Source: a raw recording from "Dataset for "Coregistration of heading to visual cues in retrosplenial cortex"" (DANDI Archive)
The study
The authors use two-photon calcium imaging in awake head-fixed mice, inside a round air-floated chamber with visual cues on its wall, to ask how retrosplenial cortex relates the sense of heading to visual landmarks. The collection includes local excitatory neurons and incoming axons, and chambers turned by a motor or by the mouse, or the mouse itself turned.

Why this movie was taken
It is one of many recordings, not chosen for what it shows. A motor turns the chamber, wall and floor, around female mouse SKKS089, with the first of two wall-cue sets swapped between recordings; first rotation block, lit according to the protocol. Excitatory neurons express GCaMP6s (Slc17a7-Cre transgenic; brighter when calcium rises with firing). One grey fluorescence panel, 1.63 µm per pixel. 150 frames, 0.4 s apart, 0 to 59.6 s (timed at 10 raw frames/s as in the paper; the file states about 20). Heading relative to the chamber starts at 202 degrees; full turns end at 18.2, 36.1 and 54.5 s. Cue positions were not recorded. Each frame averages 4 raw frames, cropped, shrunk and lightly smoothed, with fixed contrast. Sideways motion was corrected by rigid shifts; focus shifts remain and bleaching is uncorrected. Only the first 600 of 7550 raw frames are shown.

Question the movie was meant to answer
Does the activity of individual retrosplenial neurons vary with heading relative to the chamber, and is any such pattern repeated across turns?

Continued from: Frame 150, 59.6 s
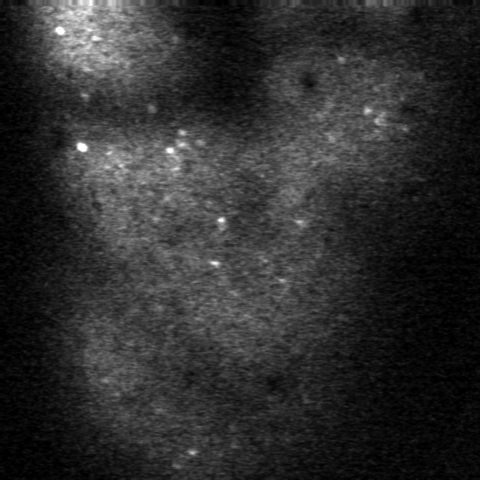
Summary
Retrosplenial cortex combines visual landmarks with a sense of heading. A motor turns the visual surroundings while the head stays fixed, so these neurons receive moving cues without matching vestibular input. GCaMP6s brightens as firing admits calcium and fades over a second or more.

Activity is sparse and keeps changing hands. A group of three cells rises by 0.8 s, another small group at 3.2 to 4.8 s, and others from 6.0 s stay bright for about five seconds. Cells rise together near 17.6, 24.4, 36.8, 42.8 to 43.6, 47.6 and 56.0 s, but several of these rises collapse quickly as the tissue shifts, so depth movement probably contributes. The large steady cell sits at the display limit until about 41 s, so modulation before then would be hidden. It dims, is missing at 47.6 s, returns weakly near 53.2 s and fades again.

The tissue's fine texture also changes slowly in one direction through the minute, more than in four other recordings compared. Of 44 cells that become strong in turn one, only 13 do so in turn three. Slow depth drift probably explains part of this turnover, and firing the rest.

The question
Partly. Individual neurons clearly vary during each turn, but a repeated dependence on heading is not established. Across about 200 bright spots, activity was no more alike from turn to turn than when the turns were slid against each other by random angles. The same comparison recovers most strong bursts added at a fixed heading, but only a third of weak ones. It finds modest repetition above chance in two other recordings, one from this mouse with the second cue set.

A few cells come closest. The strong lower-cluster neuron falls at nearly the same heading in turns one and two and, weakly, three, but its rises do not match. A cell along the upper dark band is bright early in turns one to three, but also at 12 s. One weak cell between the steady cell and the lower cluster rises within the first 90 degrees of all four turns, but elsewhere too. Among so many cells, such matches are expected by chance. The original edge neuron, bright near the starting heading at 0.0, 18.4 and 36.8 s, is also bright at most other headings, and a different edge neuron is active at the end. Weak tuning hidden by drift, movement or arousal is not excluded. In rats, retrosplenial head-direction cells followed a rotating arena's visual cues at first, then lost directionality (PMC10216047); three turns here cannot show whether that happens.

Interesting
1. A similar set of neurons shines at 47.6 and 59.6 s, at headings about 125 degrees apart, including the second edge neuron, the central neuron and one in the brightest neuropil. Most come up repeatedly after 42 s, often as the tissue glow rises by about 10% and the frame margin fills. This could be an ensemble tied to arousal or the same movement in depth. I favour movement, moderately, though the mouse may have been aroused when it moved. Pupil and movement tracking with a calcium-independent red marker would separate these.

2. The large steady cell is strong for about 41 s, disappears, then returns weakly for about a second. It could have ended prolonged firing or left the focal plane; the return together with a frame shift leans me slightly toward depth. Shifts of a few micrometres usually alter a 10 µm cell body only modestly (PMC7318612), so a larger drift would be needed. Volumetric imaging with a red marker would show whether it is still in view, and cell-attached recording whether it had been firing.

3. The lower-cluster neuron stays bright for about 13 s in turn one and over 10 s in turn two, while others are up for only about two. They may differ in firing pattern or input. Confidence is low, since movement can shorten a signal and the display limit can lengthen one. Spike recording with imaging across many turns, including with a still chamber, would test this.

